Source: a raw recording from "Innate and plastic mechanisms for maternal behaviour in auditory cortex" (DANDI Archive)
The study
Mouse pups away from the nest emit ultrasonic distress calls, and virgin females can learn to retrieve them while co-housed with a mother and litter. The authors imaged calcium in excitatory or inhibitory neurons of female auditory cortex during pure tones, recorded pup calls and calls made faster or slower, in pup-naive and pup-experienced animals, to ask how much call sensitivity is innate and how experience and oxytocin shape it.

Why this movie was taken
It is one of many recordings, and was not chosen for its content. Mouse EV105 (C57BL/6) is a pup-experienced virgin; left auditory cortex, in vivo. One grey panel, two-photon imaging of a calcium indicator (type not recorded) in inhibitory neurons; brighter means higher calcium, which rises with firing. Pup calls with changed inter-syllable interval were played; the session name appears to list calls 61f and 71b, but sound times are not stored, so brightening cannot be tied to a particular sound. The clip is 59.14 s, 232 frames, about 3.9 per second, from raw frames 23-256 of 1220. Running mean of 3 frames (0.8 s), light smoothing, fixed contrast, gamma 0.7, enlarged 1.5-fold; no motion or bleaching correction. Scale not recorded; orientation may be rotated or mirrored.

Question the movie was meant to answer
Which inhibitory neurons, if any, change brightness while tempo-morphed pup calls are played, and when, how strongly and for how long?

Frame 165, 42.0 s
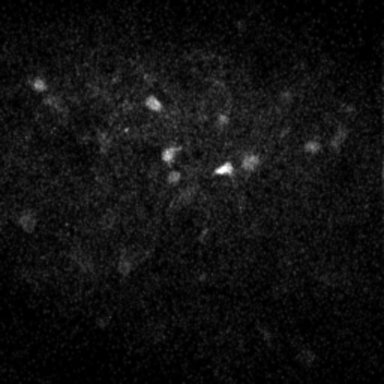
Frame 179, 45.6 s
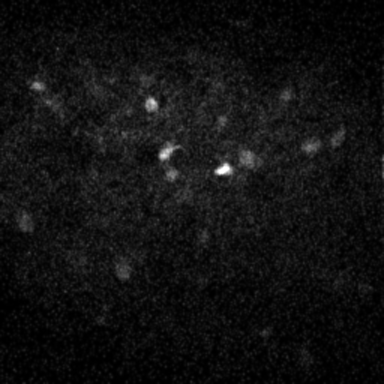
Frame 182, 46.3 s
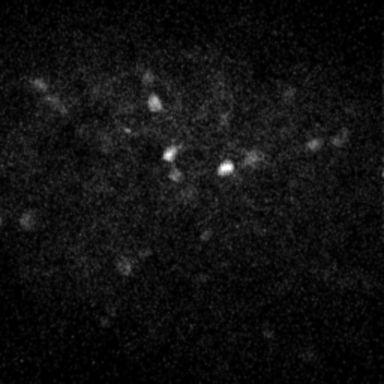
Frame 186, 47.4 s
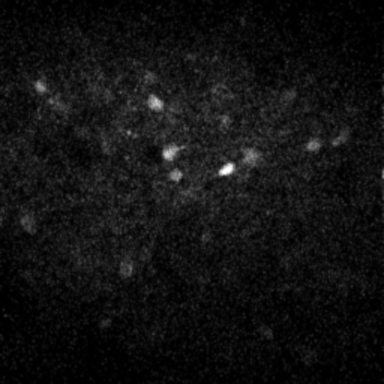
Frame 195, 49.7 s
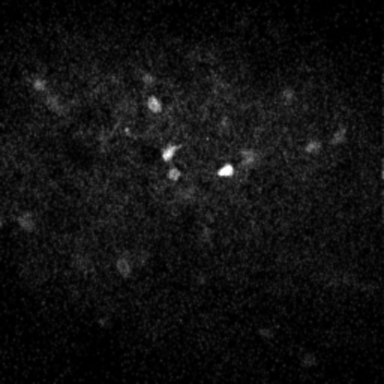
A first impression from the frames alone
A single normally dim interneuron brightens in about a second and decays over several seconds. Frames: a barely visible soma becomes distinct at 42.0-42.2 s, is still clear at 43.8 s, fainter at 45.6-47.4 s and near rest by 49.7 s. Neighbouring somata keep changing outline with depth, but this decay outlasts those swings. Fast rise and slow fall are the known form of a calcium transient after a burst of spikes. The small second rise near 44.0 s could be a second burst. The decay is long, so prolonged firing, slow extrusion or indicator kinetics are all possible. Linking it to a call would be a guess, because sound times are not stored.

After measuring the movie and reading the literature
A dim inhibitory cell briefly lights up
One faint inhibitory neuron in the hearing cortex of a pup-experienced mouse about doubled in brightness within roughly a second and faded over several seconds, most likely an ordinary burst of firing of unknown cause, and it brightened twice more in another recording of the same field.

What cannot be tested comes first. Sound times, a reference colour channel and the remaining raw frames are missing, so neither the cause of this event nor the spiking behind it is shown. The claim covers one soma in one mouse.

A neuron that fires a burst takes up calcium quickly and clears it slowly, so a sharp rise and drawn-out fall in a soma is what an indicator is built to show. The question was whether a faint soma really did this, or whether the moving brain carried it into focus.

It did. The soma stands about 148 units above its neuropil at rest, climbs in about a second to 470 at 42.2 s, roughly doubling its raw brightness, then falls with a time constant near 4 s and is at rest by 49.7 s.

Could processing have made it? The 0.8 s running mean blurs the rise and stretches the event slightly, but cannot create seconds of brightness. Single-plane imaging could let depth motion mimic it. I matched frames on the appearance of 14 other structures: 14 of 14 event frames exceeded all their matches, and none of the 14 structures showed a comparable excess. This control is moderate, since the features predict held-out structures with r of 0.62 at best. The clip is an excerpt, so the cell's usual rate of events is unknown.

Some measurements go against a clean, solitary event. Field neuropil and several neighbours rise by about one SD in the same seconds, while others fall. The footprint shifts 2.8 px during the decay; one neighbour shifts similarly but two bright somata do not. Two neurite-like structures in the clip brighten more strongly. The proposed second burst is within noise, and the later shoulder coincides with field displacement.

The soma repeats in 1 of 2 other clips of the field: two events with matching footprint, 22 of 22 frames above their depth matches. The first accompanies a field-wide rise and several brightening cells, so this neuron can also join shared events. In the tone clip there is only a three-frame excursion, in a less well matched plane. Similar brightenings of other structures occur in 5 of 5 opened movies, including a naive animal, though these were not depth-matched.

An ordinary calcium transient is the best reading. How much of the tail is indicator and how much continued firing is open; fitted decays of 4.1, 5.4 and 2.5 s hint at some firing.

The source paper could not be opened; its abstract concerns population tuning to syllable interval. The nearest paper opened shows interneuron transients with rapid rise and slow decay, checked electrically; interneurons active apart from neighbours are also in print. Nothing is left as new but one more example.

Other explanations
1. Depth motion brings the soma into focus: about 3%. For: somata visibly change outline, and the depth control is imperfect (held-out r at most 0.62). Against: 14/14 event frames exceed all depth matches, none of 14 other structures shows a comparable excess, and the decay spans several depth swings.
2. Neuropil or an overlapping process contaminates the soma: about 4%. For: field median neuropil rises from about 120-128 just before to about 143 (mean 136, SD 11); some neighbours rise about 1 SD in frames 163-176 (UL 568 to 672, r340 208 to 247, r310 518 to 580, (205,234) 145 to 178), while others fall (fuzzy 749 to 629, r285 259 to 192). Against: the local ring rises about 30 units against about 320 for the soma, and the footprint is compact. The 2.8 px centroid shift from peak to decay could suggest two structures; the fuzzy neighbour moves 2.4 px over the same windows, although the oval and brightest somata move less than 1 px, so this is not fully excluded.
3. Glial or aggregate signal: about 1%; the record describes indicator in inhibitory neurons.
4. Within the main explanation, one burst plus slow indicator versus prolonged firing: about 50:50, not separable here.
5. Call-evoked versus spontaneous versus movement-linked: cannot tell. In 484 the first event comes with a field-wide neuropil rise (about 185 to 281) and brightening of several somata.

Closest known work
Nearest opened: PMC6462485 (passage): PV and SST interneurons with GCaMP6f show a rapid rise coincident with calcium influx and a slow decay, checked by cell-attached recording. Same: the shape of the event. Differs: low-magnesium seizure preparation, known indicator and subtype. What is left as new: nothing beyond one more example in one cell.
PMC6557841 (opened, passages): awake V1 interneurons; PV and VIP cells highly synchronised, while 42% of active SST cells (77 of 184) were spontaneously active but uncorrelated with SST neighbours. Same: an interneuron active largely alone. Differs: visual cortex, identified subtypes; our cell joined a shared event in 484.
PMC10345144 (opened, passages): two-photon GCaMP6f of A1 interneurons with motion and neuropil correction. Differs: noise damage, sound-aligned.
PMC4460767 (opened, passages): VIP cells in A1, spike recordings, not calcium.
PMC7318612 (opened, one passage): correction of depth-motion artefacts.
PMC8387235 (opened, passages): GCaMP6s photometry of co-housed virgin auditory cortex; bulk signal.
PMC7677212 (source; not openable).

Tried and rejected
Depth-swing explanation: matching on 14 other structures, in-sample and cross-validated regression, and a leave-one-out scan of 14 structures; rejected, but the depth marker is only moderate. Neuropil contamination by ring: rejected as main cause. 'Second burst' near 44 s: not above noise; shoulder near 47 s probably displacement. Uniqueness within the clip: rejected. The blind grid scan found the target and the visible neurite events, so the method detects visible cases; the target's 3 s score was 5.1, fifth to tenth among sites rather than first. Centroid shift as evidence for two structures: not decisive.

